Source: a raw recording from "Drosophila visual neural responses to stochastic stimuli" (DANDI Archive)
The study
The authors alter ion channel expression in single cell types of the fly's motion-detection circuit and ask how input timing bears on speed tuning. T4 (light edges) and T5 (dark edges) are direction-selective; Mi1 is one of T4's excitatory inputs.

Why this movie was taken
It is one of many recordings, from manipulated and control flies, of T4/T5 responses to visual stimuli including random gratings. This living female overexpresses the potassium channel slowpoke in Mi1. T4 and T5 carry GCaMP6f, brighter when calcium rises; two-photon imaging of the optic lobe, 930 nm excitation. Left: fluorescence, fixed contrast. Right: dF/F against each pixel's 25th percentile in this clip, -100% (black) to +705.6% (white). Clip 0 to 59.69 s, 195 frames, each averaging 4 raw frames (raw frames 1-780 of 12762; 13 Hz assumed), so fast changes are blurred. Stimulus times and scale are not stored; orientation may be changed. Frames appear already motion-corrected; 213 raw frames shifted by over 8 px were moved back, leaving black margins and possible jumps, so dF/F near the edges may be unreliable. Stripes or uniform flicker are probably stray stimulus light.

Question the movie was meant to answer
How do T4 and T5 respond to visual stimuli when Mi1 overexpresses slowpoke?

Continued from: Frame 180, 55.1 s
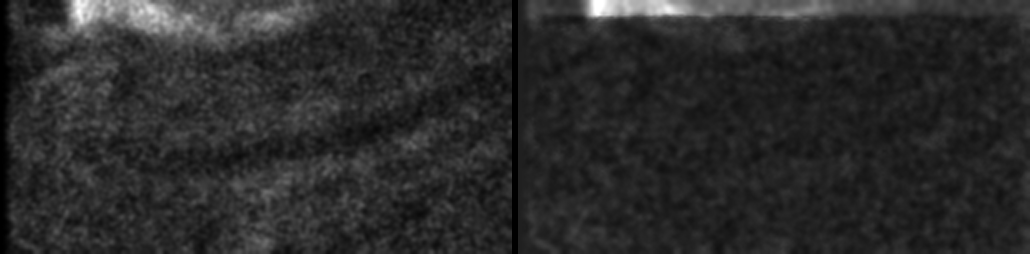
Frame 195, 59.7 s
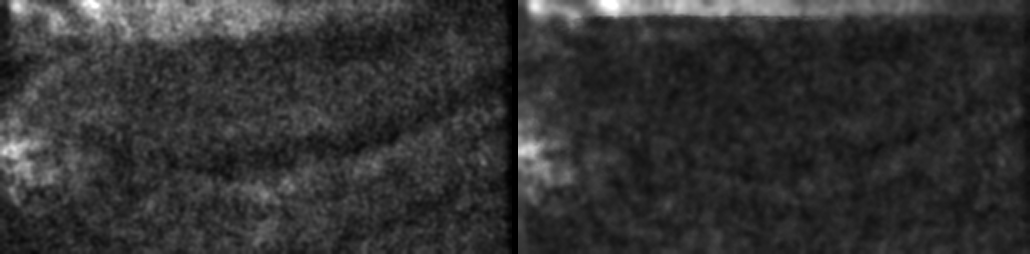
T4 and T5 probably stay at low calcium for about four more seconds, until a cluster of labelled processes brightens at a field border in the clip's last moments. The bands keep their outline and low dF/F to 59.1 s; a faint strengthening of their edges at 58.2 s comes with a dark line along the strip, as slight sliding would produce.

Within the last 0.6 s a lumpy, branched patch appears at the border where the first sweep began, while the dark strip barely moves. It resembles the cluster that opened that sweep at 11.1 s, about 48.6 s earlier. In five other flies activity also rises between about 58 and 59.7 s, and in three of them it repeats most closely the pattern seen about 49 s before. The stimulus sequence has therefore probably started over, and GCaMP6f could rise this fast in the first T4/T5 processes recruited. Lumps at the nearby corner leave some room for tilt.

The clip ends before any sweep can develop. T4 and T5 remain inseparable and no matched control is shown, so slowpoke's effect through Mi1 stays unmeasured.

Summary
T4 and T5 compute the direction of light-edge and dark-edge motion. In other work, Mi1 excites T4 when light increases, and T4/T5 axons map visual space onto four lobula plate layers, one per preferred direction (PMC5582866). Extra slowpoke should repolarise Mi1 sooner, probably shortening its drive onto T4.

Here, T4/T5 activity crossed the field four times, taking about two to three seconds each. At 11.1–13.5 s and 24.0–25.8 s it ran one way, in the part of the band farther from the dark strip. At 33.2–35.7 s and 45.5–47.4 s it ran the opposite way, less than half as far from the strip. Neighbouring lumps rose several-fold and faded in turn. Calcium was low between, notably at 14.8–21.2 s, 27.7–31.1 s and 53.8–59.1 s. Tissue displacement blurred the first, second and fourth sweeps and probably caused the bands at 0.9, 7.1 and 52.6 s. A patch at 59.7 s may open a repeat of the sequence.

Five other flies of the dataset, two with the same manipulation and three labelled as CT1 driver controls, show sweeps at the same times and in the same directions. Two had no large frame shifts. A shared visual stimulus, not tilt, is therefore the likely cause.

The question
The movie answers this in part. T4/T5 neurons in this fly still give strong, retinotopically ordered responses, best seen at 33.2–35.7 s, and opposite sweeps use different layers, so direction selectivity probably survives slowpoke in Mi1.

How slowpoke changes the responses is not answered. T4 and T5 are inseparable here, and T5 lacks direct Mi1 input, so it could carry much of the signal. Stimulus speed and edge polarity are not stored. The flies compared are CT1 driver controls, not matched Mi1 controls, and three against three with different planes cannot show a change in size or timing. The quiet periods do not show a weakened T4, since other flies show no sweeps then either.

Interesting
First, the direction of the sweep went with its depth in the band, in this fly and in four others measured. I am fairly confident that these are two layers with opposite preferred directions. Recording with logged stimuli, and reversing the motion at one position, should swap the active layer.

Second, each direction was swept twice. One pass may be a light edge and the other a dark edge, so one would be mainly T4 and the other mainly T5. This is a guess. Logged edge polarity would test it, and slowpoke in Mi1 should then change only the light-edge pass.

Third, a weaker response across the strip ran level with or just behind the front, most clearly at 45–47 s, and did so in other flies. It may be T4 or T5 dendrites; the lobula, which faces the lobula plate and connects to it without crossing (PMC6797552), is one candidate. My confidence is moderate. Separate T4 and T5 drivers would decide.

